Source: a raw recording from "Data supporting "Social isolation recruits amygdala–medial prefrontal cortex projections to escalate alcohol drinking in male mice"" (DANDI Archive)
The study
The authors image neurons of the basolateral amygdala or medial prefrontal cortex in male mice, before or during social isolation, in a cued two-bottle drinking task and a resident-intruder task. They ask how isolation and the amygdala-prefrontal pathway affect alcohol drinking and neural responses to alcohol and social contact.

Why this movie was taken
It is one of many recordings, not selected for what it shows, so it may be uneventful. Freely moving male mouse Cohort16-M2-3, before isolation, 15% alcohol versus water, trial 14 of 30, both bottles offered. One-photon miniscope imaging of the basolateral amygdala through a GRIN lens; GCaMP7f brightens when a neuron is active. Left: background-filtered fluorescence. Right: each pixel minus its 25th percentile in this clip (a difference, not dF/F). 200 frames, 0 to 59.7 s, about 0.3 s apart, each averaging 3 raw frames. Cue light at 9.8 s signals about a minute of access. Water licks: 1 at 1.7 s, 80 from 12.8 to 44.2 s, 7 from 47.4 to 51.2 s, 4 from 58.6 to 59.5 s; no alcohol licks. Fixed contrast; no motion or bleaching correction by the preparers; the picture may be rotated or mirrored; spatial scale not recorded.

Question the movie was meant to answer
Does the activity of basolateral amygdala neurons change around the cue or during licking, and if so, in which cells and when?

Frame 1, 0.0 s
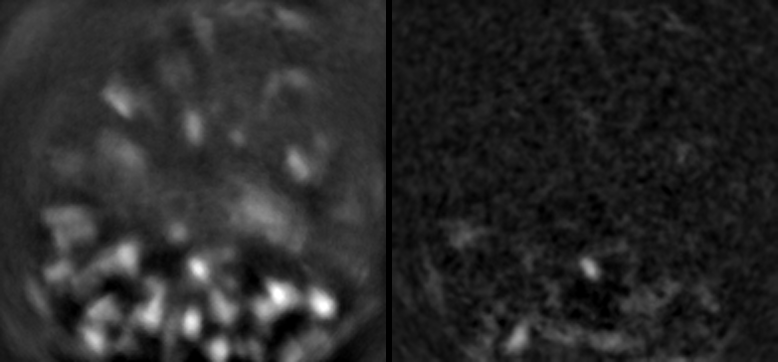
The basolateral amygdala is a cortex-like nucleus, in which most neurons are glutamatergic principal cells and a minority are GABAergic interneurons that restrain them. In other work, principal cells fire sparsely, and separate subsets respond to predictive cues, rewards, threats or social contact, then pass that information to targets such as the medial prefrontal cortex. When a neuron here fires a burst, calcium enters through voltage-gated channels and binds GCaMP7f, which brightens within a fraction of a second and fades more slowly, so each signal reports recent spiking rather than single spikes. The trial asks which cells change when the cue light announces the bottles, and which change as this still group-housed mouse licks, in this case only water.

At the start, before the cue, the population is mostly quiet. A dense cluster of somata, with more scattered and blurrier cells beyond it, is visible in the filtered fluorescence, but that brightness mixes resting calcium, expression level and depth of focus. Above their own low level, only one compact cell at the cluster's edge and another deeper in it clearly stand out, probably from spontaneous firing, since no lick has yet been recorded. Fainter patches nearby could be out-of-focus neuropil or slight brain motion.

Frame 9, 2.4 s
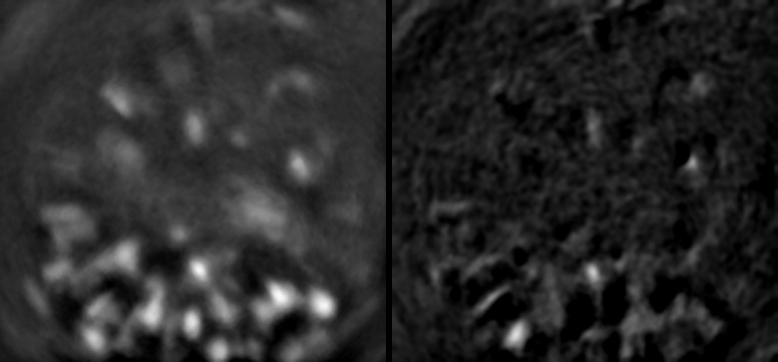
Two cells continue to carry the activity while the rest of the population stays near its low level, as expected of sparse, spontaneous firing before the cue. The compact neuron at the cluster's edge holds its raised GCaMP7f signal for about a second, then dims slightly by 1.5 to 2.1 s, probably because its firing slackens and calcium is being cleared. The deeper neuron does the opposite: it is clearly brighter by 1.5 s and stays so, suggesting a fresh burst. Since that rise is already visible around or just before the single water lick at 1.7 s, one lick gives no good reason to call it a drinking response.

At 2.4 s many cells abruptly gain paired bright and dark edges, which means the tissue shifted under the lens, probably as the mouse moved its head; the apparent new signals, including the crescent on a scattered cell, should not be read as a population response.

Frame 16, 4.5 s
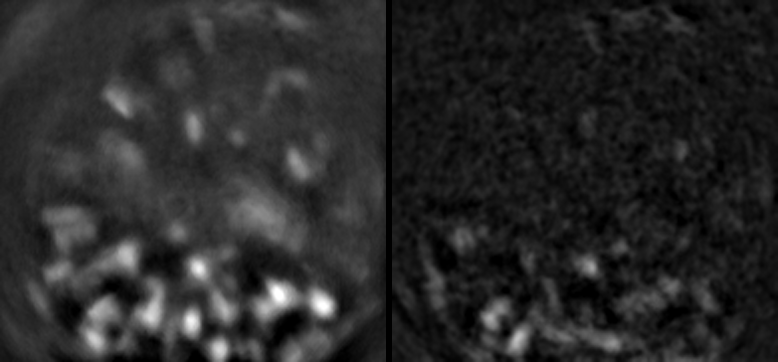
The same two neurons still carry the clear pre-cue activity, with no sign that the wider population has been recruited. The deeper neuron keeps its raised GCaMP7f signal until about 3.6 s, then dims through 4.5 s, as expected if its burst has ended and calcium is being pumped out of the cytoplasm, though tissue displacement may exaggerate the last part of the fall. The compact neuron at the cluster's edge stays modestly elevated with only small fluctuations, so it is probably still firing at intervals. With no licks in this interval, these signals look like ongoing activity rather than drinking responses.

The paired edges at 2.4 s vanish by 2.7 s, return at 3.0 s and fade again, too fast and too uniform for calcium, which supports the brain-motion reading. By 4.5 s a neighbour of the deeper neuron looks brighter, but patches and streaks appear across the cluster at the same time, so renewed displacement could explain it; only persistence would suggest real firing.

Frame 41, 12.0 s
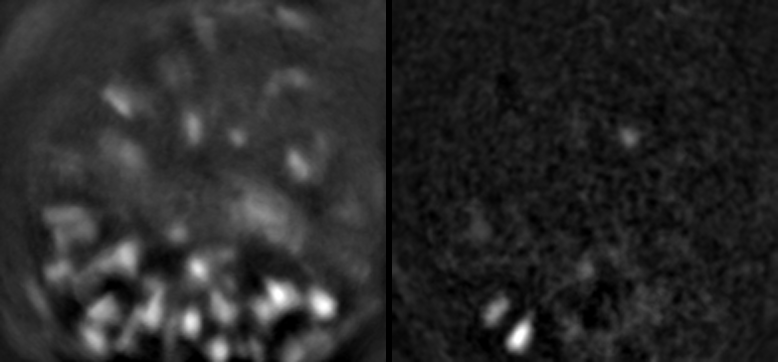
The deeper neuron fires strongly again before the cue. Its GCaMP7f signal climbs from 4.8 s to a peak at 6.0 s, more than twice its earlier level, and has fallen to a little over half of that peak by 12.0 s, although the saturated display makes the fall look slight. That is slow for the clearance of one short burst, so the cell probably goes on spiking at a declining rate. The decline is under way before the light, with no step at 9.8 s. Its neighbour, brighter since 4.5 s, is still faintly visible at 5.7 s, when background filtering darkens the surroundings of the very bright cell, and it steps up further at about 8.1 s. Real activity is therefore likely, at least from then. Whether the two are connected, share input or coincide by chance cannot be told.

A small scattered cell away from the cluster switches on at 8.7 s, about a second before the 9.8 s cue, so the light cannot have triggered it. It dims by 10.5 s and partly recovers from about 11.1 to 12.6 s; this follows the cue, but the change is small. The compact edge neuron is down to about half its starting level by 12.0 s, and no other cell clearly switches on after the light. A small patch beside the deeper neuron looks brighter from 11.1 s, but it also brightens whenever the tissue shifts. The widespread patches at 6.9 s are another brain movement.

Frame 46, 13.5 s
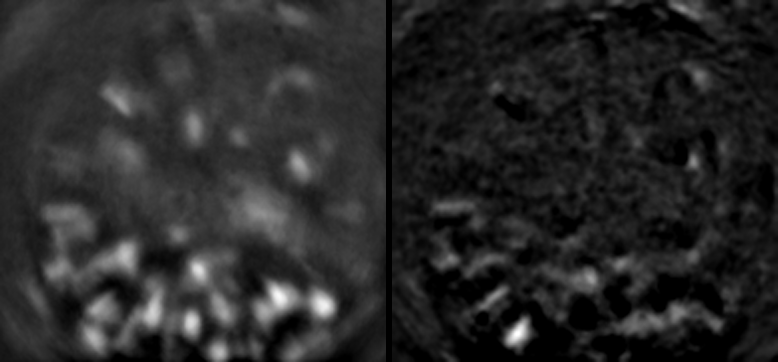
Water drinking begins here (first lick of the bout at 12.8 s), but no neuron clearly switches on with it. The deeper neuron is already strongly active, and its GCaMP7f signal passes through lick onset without a step, continuing the slow decline that began before the bout. Its neighbour also stays raised until 13.2 s; its thin streak at 13.5 s cannot be read as a drop in calcium.

The small scattered cell is still lit at 12.6 s, then weakens, but a dim spot remains at 13.2 s. This gradual fall fits calcium clearance after its earlier firing; inhibition as licking starts is possible, but one coincidence cannot show it. The compact edge neuron remains faint.

At 13.5 s, bright bands and dark gaps appear across the cluster and around distant cells together, which indicates tissue displacement, probably from head movement while drinking, and could hide small early lick responses.

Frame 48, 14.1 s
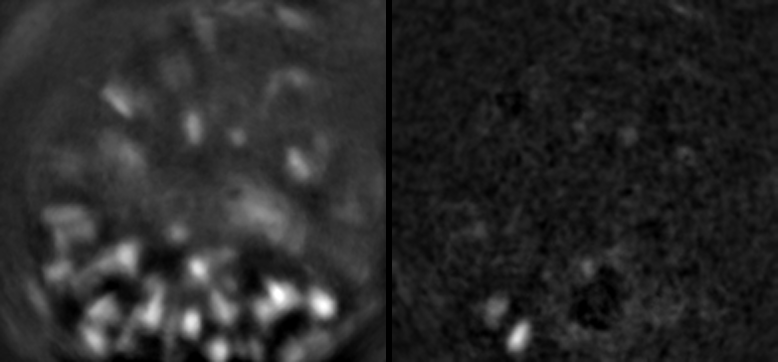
The deeper neuron and its neighbour remain the main active cells about a second into the water bout, and steadier tissue now confirms that early licking has not recruited the wider population. The bands and gaps of 13.5 s are gone by 13.8 s, far too fast for calcium clearance across so many cells, which supports displacement. The deeper neuron is still clearly bright at 14.1 s, though below half of its pre-cue peak, and its neighbour is again a compact, moderately bright soma, so its streak was a motion effect, not a loss of activity. Both were raised before the first lick, so this is continued, waning activity rather than a response to drinking.

The small cell at the cluster's edge and the scattered cell stay faintly raised in both steady frames; these are remnants of signals that were stronger before the bout, not lick responses. A dark patch within the cluster is no sign of inhibition: its fluorescence has been about this low since the recording began, so nothing switched off there when licking started.

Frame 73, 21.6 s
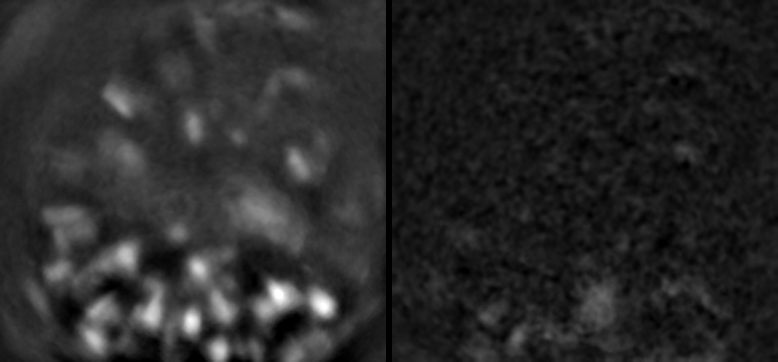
The two neurons that were active before drinking go on quietening during the water bout, while a different part of the cluster becomes active. The deeper neuron's GCaMP7f signal is clearly lower by 16.5 s, holds there until about 18.6 s, and is only a faint trace at 21.6 s; its neighbour dims in parallel. This continues a decline that had already taken the deeper neuron to about half of its peak before the first lick, so lick-related inhibition is not needed to explain it. The slow course fits firing that tapers off, although slow calcium clearance after strong firing may add to it.

The dark patch within the cluster stays at its starting level through 16.5 s, then switches on: between 19.2 and 20.1 s its signal jumps, and it is a broad bright patch at 20.4 s, still raised but weaker at 21.6 s. This probably reflects a burst in an out-of-focus cell, or in several overlapping cells and their neuropil. It comes about seven seconds after the first lick of the bout, so it does not mark lick onset. Brain movement at 18.0 and 19.2 s could hide a small earlier start, but the patch persists in steady tissue.

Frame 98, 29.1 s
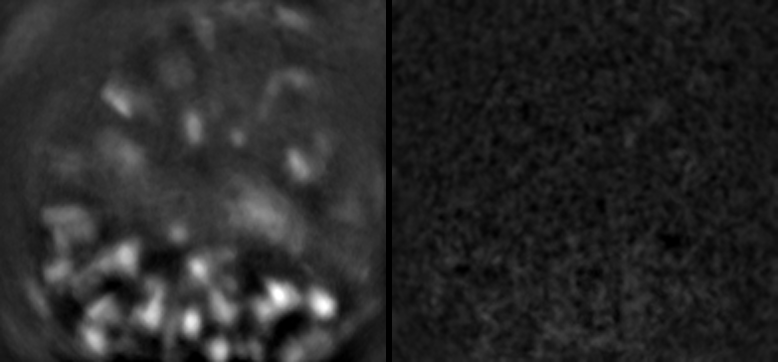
The imaged population falls quiet in the middle of the water bout. In the steadier tissue at 24.0 s, the patch that lit up within the cluster is only a faint trace, and by 29.1 s it no longer stands out. It was therefore a decaying transient rather than activity held throughout drinking, although its fluorescence remains a little above its level from before the event. The deeper neuron is also a small faint spot at 24.0 s, about a tenth of its pre-cue peak, and has faded by 29.1 s; its neighbour is similarly low. Neither fires a new burst in the steady frames, and both probably return to near resting calcium.

If licking continues here, as the long bout suggests, it does not require strong raised activity in these cells. Constant firing would be hidden by subtracting each cell's own low level, however. Overall brightness is stable, so general bleaching does not explain the quiet. The streaks at 22.8, 25.2, 26.7 and 27.9 s change orientation and vanish together, so they indicate repeated brain displacement, perhaps from drinking movements, and could mask brief responses.

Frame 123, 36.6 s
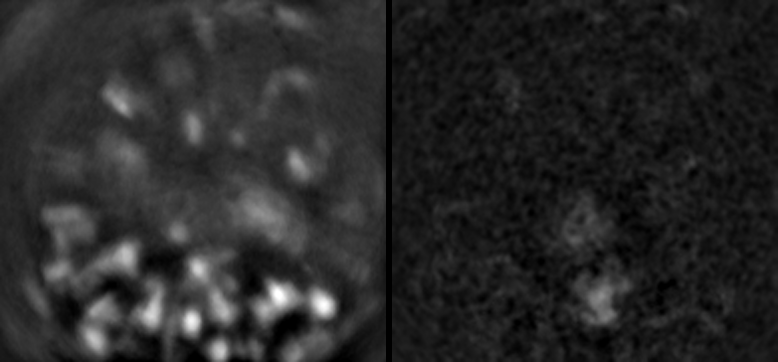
Sparse activity returns late in the water bout, in a sequence of cells rather than across the population. A compact neuron within the cluster, dark at 30.3 s, is already bright at 31.2 s in steady tissue and peaks by 31.8 s. Its signal halves in about two seconds and is a weak spot by 34.2 s, which fits a spike burst followed by calcium clearance, perhaps prolonged by some further spikes.

As it fades, a broad, diffuse source just outside the cluster ramps up over about two seconds, faintly at 33.0 s and clearly by 34.2 s. A slow ramp suggests gathering activity in an out-of-focus cell or in several cells and neuropil. Then, at about 34.5 to 35.4 s, the broad patch beside the compact neuron fires again: it occupies the same place as the patch that lit up at 20.4 s, so it is probably the same source. Both broad signals are weaker at 36.6 s; their order could reflect shared input or chance. The dark spots beside the compact neuron from 31.5 to 34.2 s may come from background filtering and movement, so they do not show inhibition.

All this starts about 18 s after the bout's first lick, so it does not mark drinking onset; a link to individual licks or pauses remains untested.

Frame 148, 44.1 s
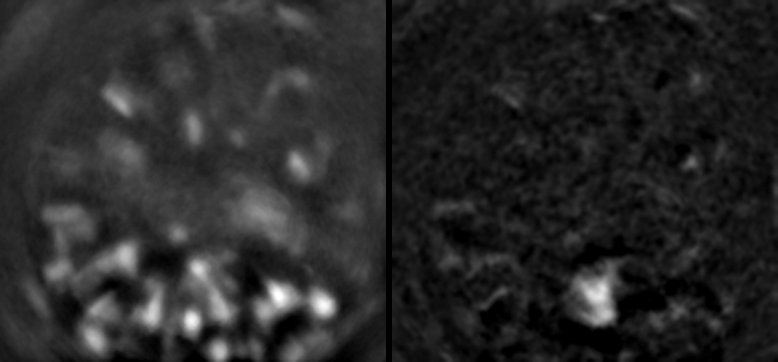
The broad source within the cluster fires hardest near the end of the water bout, giving one of the clearest events of the trial. It is only faintly raised through 40.5 s, then its GCaMP7f signal climbs to about twice its 35.4 s peak by 42.0 s and is still high at 42.9 s in steady tissue, so displacement cannot explain it. A climb lasting more than a second suggests repeated spiking. It occupies the place that brightened at 20.4 s and again at 35.4 s, so this is probably the third event of one source that fires intermittently. It spreads across the space between sharper somata, which suggests a cell out of focus or several overlapping cells. The dark ring around it probably comes from background filtering, not inhibited neighbours.

The diffuse source outside the cluster fades gradually and is nearly gone by 42.9 s. The burst begins more than three seconds before the bout's last lick at 44.2 s, so it marks neither drinking onset nor, clearly, its end. At 44.1 s the source remains bright, but renewed displacement distorts it.

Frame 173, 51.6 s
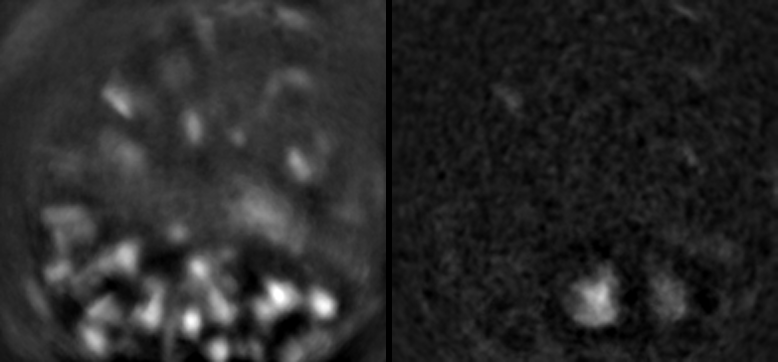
The broad source within the cluster outlasts the long water bout, then fires again during the next short run of licks. Its GCaMP7f signal stays raised in steady tissue at 45.3 and 46.5 s, after the bout's last lick, and declines smoothly, halving in about five seconds, to roughly a third of its peak by 49.2 s. Firing that tapers off after the burst is likely, though slow calcium clearance after intense firing could contribute. The decline runs into the short run of seven licks that starts at 47.4 s, so resumed drinking did not immediately reactivate the source. It then rises abruptly from 49.5 s, about two seconds into that run, and peaks at about 50.1 s; displacement distorts the 50.4 s frame, but the steady tissue at 51.6 s confirms renewed activity, already waning.

A second, broader source beside it, only hinted at in 46.5 s, switches on between about 51.0 and 51.6 s, around the last lick of this run at 51.2 s. Shared input is possible, but one coincidence cannot show a response to stopping. The same displacement pattern at 44.1, 48.0 and 50.4 s probably reflects repeated drinking movements or posture.

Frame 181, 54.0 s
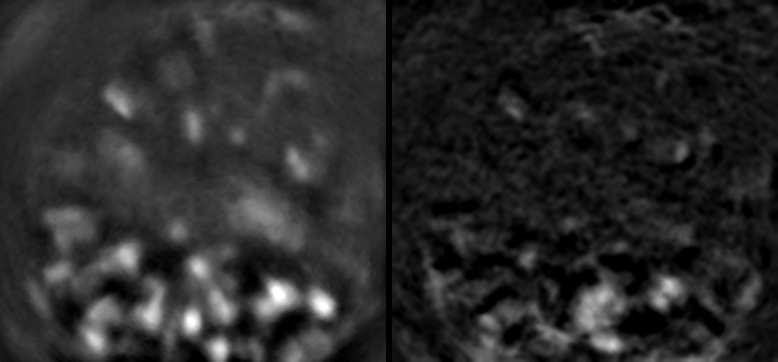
The two neighbouring sources in the cluster stay active after the mouse stops licking, and no wider recruitment is evident. The main source holds a strong GCaMP7f signal in the steady tissue at 51.6 and 51.9 s, then looks slightly dimmer by 53.1 s while remaining well above its low level. That slow, modest decline suggests continuing spiking that is beginning to slacken. Its broader neighbour also stays raised, so its activity is more than a brief flash at the end of the lick run. Since both continue with no licks recorded, ongoing licking is not needed to sustain them; whether this reflects the pause, another behaviour or internally generated activity cannot be told from one trial.

The neighbour's sharper, brighter look from 52.5 s is not secure evidence of a new burst, because dark gaps and streaks build up across the cluster through 54.0 s. This more gradual tissue displacement probably reflects a change in head position or posture.

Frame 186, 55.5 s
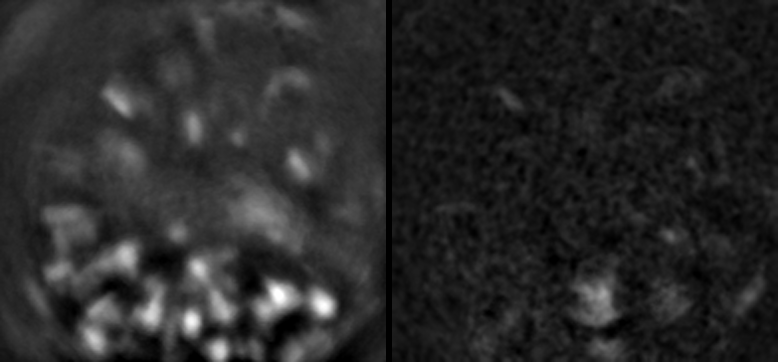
The two neighbouring sources weaken during the pause in licking, the main one more slowly. Once the tissue settles, by 55.2 s, the main source still holds a clear GCaMP7f signal about four seconds after the last lick, roughly half of what it reached at 50.1 s. This is about the rate at which it declined after its previous event, which suggests a similar tapering of spikes, slow clearance, or both. Its neighbour is only a faint, broad patch at 55.2 and 55.5 s. Its compact, bright look through 54.6 s owed much to displacement, so its real fall may be less abrupt than it appears. The decline of both could reflect loss of a shared input, but independent tapering fits equally well.

Meanwhile a slender source at the field's margin begins to brighten: it is hinted at in the displaced frames from 54.0 s and is visible in steady tissue by 55.2 s, so a new cell is probably joining as the others wane. The dark gaps and streaks persist to 54.6 s, then vanish across the field within about 0.6 s, consistent with the mouse returning to an earlier posture. No wider population activity remains beneath them. A small spot beside the neighbour appears only at 55.5 s, so it needs to persist before being called firing.

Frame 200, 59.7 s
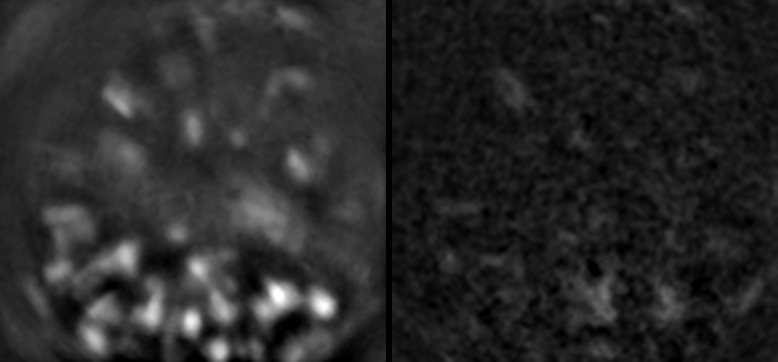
The main source goes on fading while the slender source at the field's margin becomes the clearest signal before the mouse drinks again. The main source declines smoothly from 56.1 s and is weak but still present at 59.7 s, as expected if its firing tapers off. Its neighbour looks brighter from 57.0 to 58.2 s, but the tissue shifts slightly at the same time, as it did when the neighbour last looked brighter, so only modest renewed spiking is likely and the partners cannot be said to have parted ways. The slender source is brightest from 56.1 to 57.0 s, then fades slowly and remains visible at 59.7 s, so its activity or its calcium lasts several seconds. The small spot of 55.5 s is weaker at 56.1 s and soon lost.

The diffuse source just outside the cluster, last active late in the long bout, may rise again faintly from about 58.2 s. This starts just before the four water licks from 58.6 s, and no cell clearly switches on with them. A scattered cell is faintly raised throughout the interval, so it does not mark these licks either. In this trial, activity remains sparse and shifting, with no obvious cue or lick-locked response, though small or motion-masked responses cannot be excluded.

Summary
Basolateral amygdala principal cells, restrained by local interneurons, are known to fire sparsely; here GCaMP7f reports their recent spiking as slow calcium signals. A few sources were active in turn while most of the population stayed near its low level. From the start a compact neuron at the cluster's edge was raised and slowly faded, to about half by 12.0 s. A deeper neuron stepped up at 1.5 s, then fired much harder from 4.8 s, peaked at 6.0 s and declined over about 20 s; its neighbour was clearly active by 8.4 s and declined alongside it. During water drinking a broad source within the cluster fired intermittently, with abrupt rises at about 20, 35 and 41 s, and a fourth at about 49.5 s during the short lick run. Each rise was followed by a slow decline. Between the first two rises the field fell quiet, around 29.1 s, before a compact neuron (from 31.2 s) and a diffuse source (from about 33 s) were active. A neighbour of the broad source joined at about 51.3 s and a slender source at the field's margin from about 54 s. Only weak signals remained at 59.7 s. Small brain movements repeatedly disturbed the view.

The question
The movie answers partly. Activity clearly changed in individual cells, but none was convincingly locked to the cue or to lick onset. The scattered cell switched on at 8.7 s, about a second before the 9.8 s cue. The deeper pair was already active and the deeper neuron had fallen to about half of its peak before the first lick of the bout at 12.8 s; it passed through that lick without a step. The broad source first fired about seven seconds into the bout, fired twice more during it, stayed raised after licking stopped, and fired again about two seconds into the short run. In other work, basolateral principal cells as a population follow reward retrieval and shift to the predictive cue with learning [PMC7529459]; one trial of one field, with motion and no alcohol licks, cannot show whether these cells do so.

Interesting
The broad source fired four times from one place, three times within the long lick bout and once within the short run, and not before the first bout. It might track drinking or a behaviour that accompanies it, such as pauses or posture, but four events at irregular delays are also compatible with chance; confidence is low. Align motion-corrected traces to licks, pauses and bout ends over all 30 trials, against shuffled times.

Its region looked dark while the deeper neuron was active, but this does not show competing ensembles. The region stayed at a flat low level while the deeper neuron more than doubled its signal and then lost most of it, and only looked dark relative to its later, higher level. Succession in one trial is a weak basis for mutual inhibition; test for anticorrelation in demixed raw traces across trials before silencing interneurons.

The declines were slow: the signal halved in about two seconds in the compact neuron, three to five in the broad source and seven in the deeper neuron. Firing that tapers off after each burst is likely, but overlapping cells in the out-of-focus sources and slow clearance after intense firing could contribute. Electrophysiology with imaging could separate them; repeated pairing of the deeper neuron with its neighbour across trials would support shared input.

